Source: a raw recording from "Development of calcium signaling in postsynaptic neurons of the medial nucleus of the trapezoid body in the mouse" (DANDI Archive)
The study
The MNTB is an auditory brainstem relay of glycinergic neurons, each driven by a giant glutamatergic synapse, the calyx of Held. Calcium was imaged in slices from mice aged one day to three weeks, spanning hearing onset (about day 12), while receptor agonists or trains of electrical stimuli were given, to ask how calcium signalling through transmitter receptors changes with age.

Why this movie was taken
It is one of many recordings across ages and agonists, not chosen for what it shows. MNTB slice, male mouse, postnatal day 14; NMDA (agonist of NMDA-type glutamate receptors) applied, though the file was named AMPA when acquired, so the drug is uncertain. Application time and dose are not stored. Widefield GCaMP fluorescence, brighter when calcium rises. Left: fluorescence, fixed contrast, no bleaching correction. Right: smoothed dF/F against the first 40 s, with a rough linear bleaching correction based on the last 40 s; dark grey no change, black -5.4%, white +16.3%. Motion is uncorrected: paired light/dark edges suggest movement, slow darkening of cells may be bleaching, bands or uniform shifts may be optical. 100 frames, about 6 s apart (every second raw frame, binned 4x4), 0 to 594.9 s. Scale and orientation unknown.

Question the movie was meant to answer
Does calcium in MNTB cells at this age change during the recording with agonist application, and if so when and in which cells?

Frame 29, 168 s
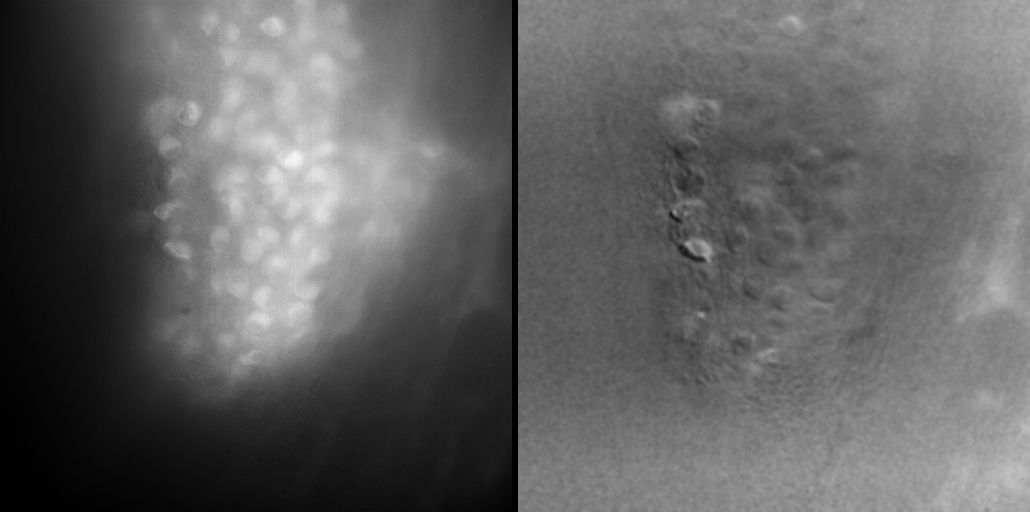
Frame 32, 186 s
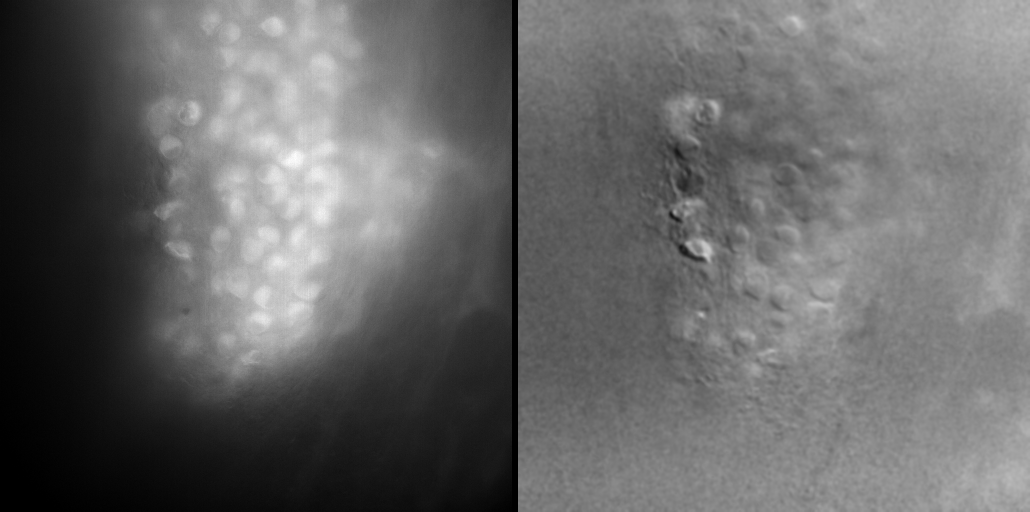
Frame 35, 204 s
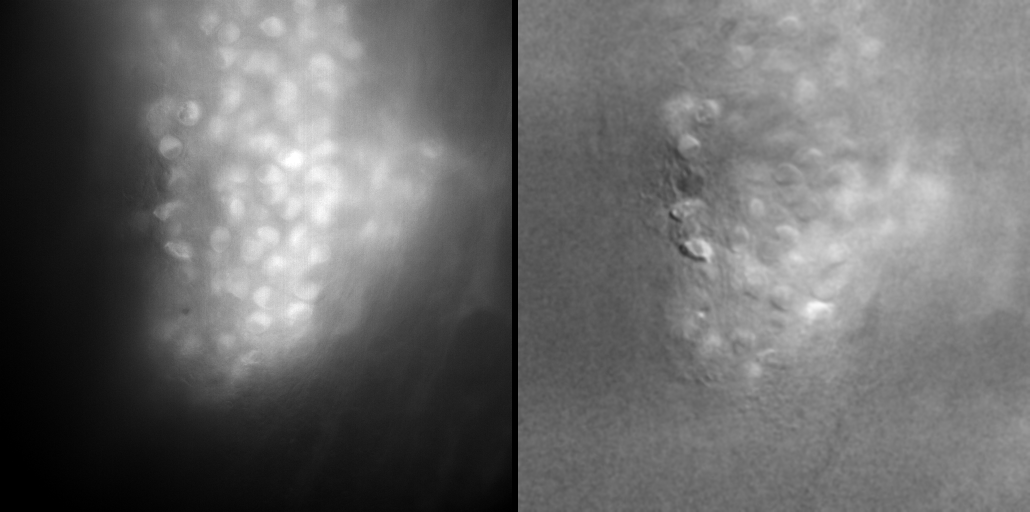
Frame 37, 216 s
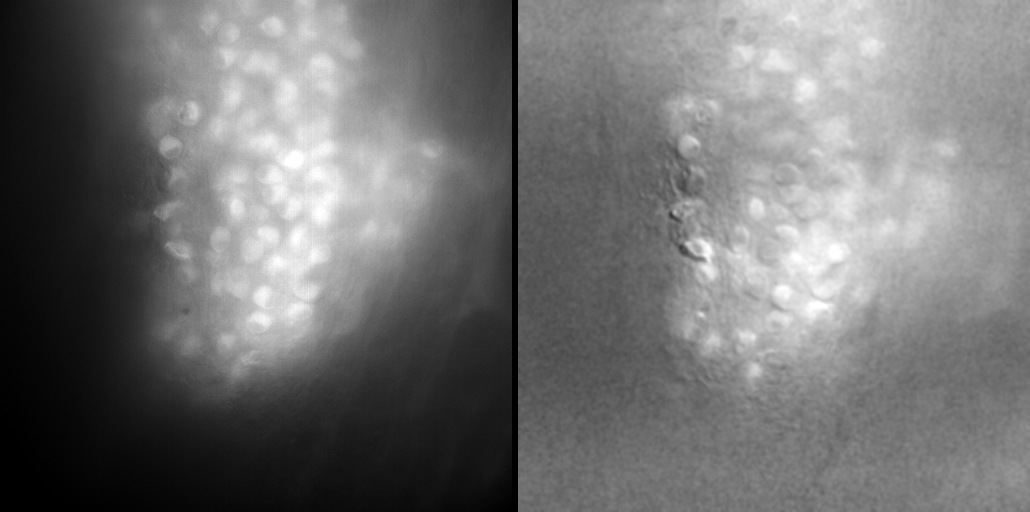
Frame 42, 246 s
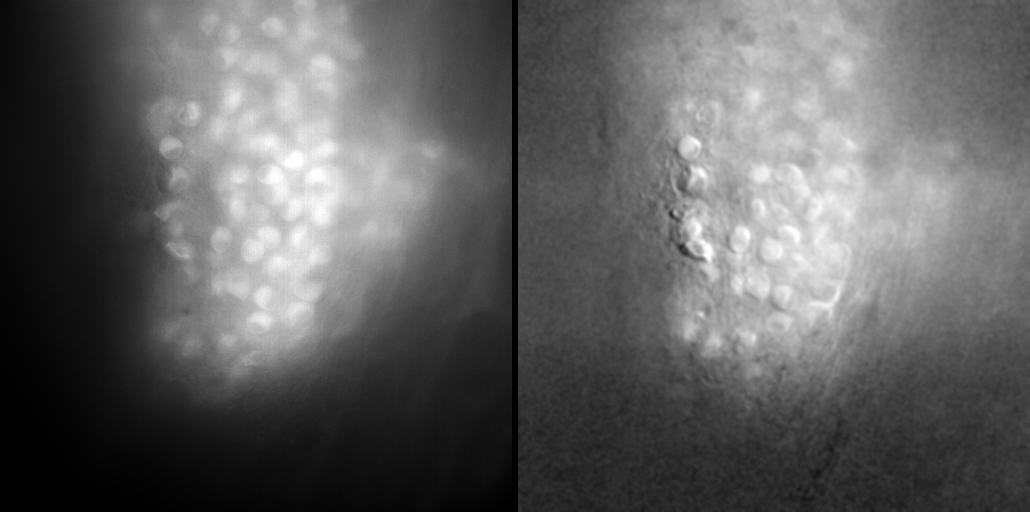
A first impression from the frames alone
MNTB neurons are recruited abruptly and one by one, then hold a plateau while neighbours join. Seen: one tapered-end soma flares at 204 s. Other cells fill across the whole body at 210-216 s and more at 222-246 s, while the early cells keep most of their signal. Adjacent cells can differ by tens of seconds, within a haze that rises more smoothly. Knowledge: low-voltage-activated potassium currents strongly limit firing in MNTB neurons of this age. Inference: a smoothly rising agonist may be turned into a cell-specific threshold event, such as voltage-gated channel opening or relief of magnesium block, followed by balanced entry and extrusion. Drug access, receptor number and excitability remain unseparated.

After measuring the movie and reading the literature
Neighbouring sound-relay neurons respond to drug at different times
In one brainstem slice exposed to a glutamate-receptor drug, 34 of 53 measured neuron signals rose measurably earlier or later than a single shared time course allows, and their brightness then fell rather than holding steady; the cause is untested.

What causes the timing differences is untested: the file has no blocker, tracer or repeat application, and its drug is uncertain (labelled NMDA, named AMPA when acquired).

What is seen is that somata in this P14 slice do not all rise together. After registration and division by a local ring, 34 of 53 responding somata fall more than one frame outside the 99% range expected from a shared time course plus their own noise; 19 do not. Hand-picked cells give 19 of 30. Half-rise times run from 165 to 242 s (5th-95th percentile), other rings keep the order, and frames show whole somata filling at different times.

Several results cut against a strong reading. Without ring division the spread falls to 12.1 s, near the haze's 8.6 s: haze dilutes the raw signal, but subtraction may also inflate differences. Cells were selected for responding. Only 9 of 37 central cells rise more steeply than a noisy haze-shaped null, and steep steps fail to repeat in two movies. The plateau is not confirmed: contrast falls to half in 30 s and a fifth in 60 s, exaggerated by defocus and bleaching. Recruitment begins near 162-174 s, not 204 s, although margin cells lie close to a small tissue shift.

Excerpting matters. Taking every second raw frame (6 s) blurs true steepness and cannot resolve fast waves; 4x4 binning and widefield haze mix neighbours and depths; the fixed display mapping clips a few pixels. None explains whole somata filling tens of seconds apart, but they limit claims about abruptness.

The spread repeats in 37 of 47 and 11 of 16 cells of the other P14 movies and 10 of 13 in one P21 movie. A second P21 movie shows no convincing response and the P8 movie clips.

Timing here shows no spatial trend or neighbour clustering. A front of 60 s would almost certainly have been found, one of 20 s usually missed. Haze rises earlier at the tapered end, and onset relates to position or contrast in other movies. Drug access therefore remains a serious rival to differences in cell sensitivity. The authors saw spikes in three of six P14 cells with NMDA and none of four with AMPA, with calcium channels unblocked; potassium currents and magnesium unblock are inference.

The nearest paper is the source (PMC13679670), which averages 8-12 cells and reports peak and area, though captions indicate individual traces. I found no text on onset order. What is left is a modest measurement: slice averages hide cell timing. Repeating the application with a tracer would test whether order belongs to cell or drug.

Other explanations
1) Uneven drug access (depth, cut surface, myelin), about 45%, overlapping. For: bath delivery into a 200-250 um slice; margin cells among the first; haze half-rise earlier at the tapered end (rho with y -0.87; row banding may contribute); P21 rec_16244114 has a plane trend; higher-contrast cells respond earlier in 16244269 and 16244109 (rho -0.49, -0.66). Against here: no plane, clustering or sharpness link; but sharpness is a weak depth proxy and the plane test has little power below 40 s.
2) Ring subtraction inflating differences, about 20% for a large part of the spread. For: without the ring SD is 12.1 s, near the haze's 8.6 s; a cell is judged against brightening neighbours; some spots invert (y157 x294). Against: other rings keep the order, raw order correlates 0.71, cells fill as whole somata at different frames.
3) Motion, focus, illumination as the whole cause, about 5%. Against: registration, band-immune ratio, repeats. They do affect margin cells and the decay.
4) Spreading depolarisation, about 5%: no soma wavefront; a fast one is not resolvable.

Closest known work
Nearest: PMC13679670 (opened), same preparation and agonists, individual traces plotted, but only amplitude and area of slice means reported; what is left as new is the measured spread and lack of a detectable slow front. PMC3490774 (passages opened): glutamate on dorsal horn slices, calcium rises accompanied by spike bursts; other region, 10-s application, no order in the passages read. PMC1388226 (passages opened): bath AMPA/NMDA in suprachiasmatic slices, amplitudes in the passages read. PMC13314488 (passages opened): MNTB spike and channel properties vary along the tonotopic axis; no agonist imaging in the passages read. PMC12996147 (not opened, abstract): model of asynchronous dopamine-neuron bursts under NMDA-receptor activation.

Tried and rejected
Display gamma: the mapping matching the dF/F panel was used (slope 0.95 vs 1.30). One shared time course for all somata: rejected with the ring ratio (34 of 53 outside; 19 not). Slow position gradient (60 s or more across y): rejected here, faster fronts not. Focus or F0 as predictor of onset: none found here. Plateau: rejected. All-or-none step in every cell: rejected. Ring-free check: spread shrinks to 12.1 s, a result against the size of the effect. Not possible here: repeat application, tracer, blockers, depth, full-rate raw frames.

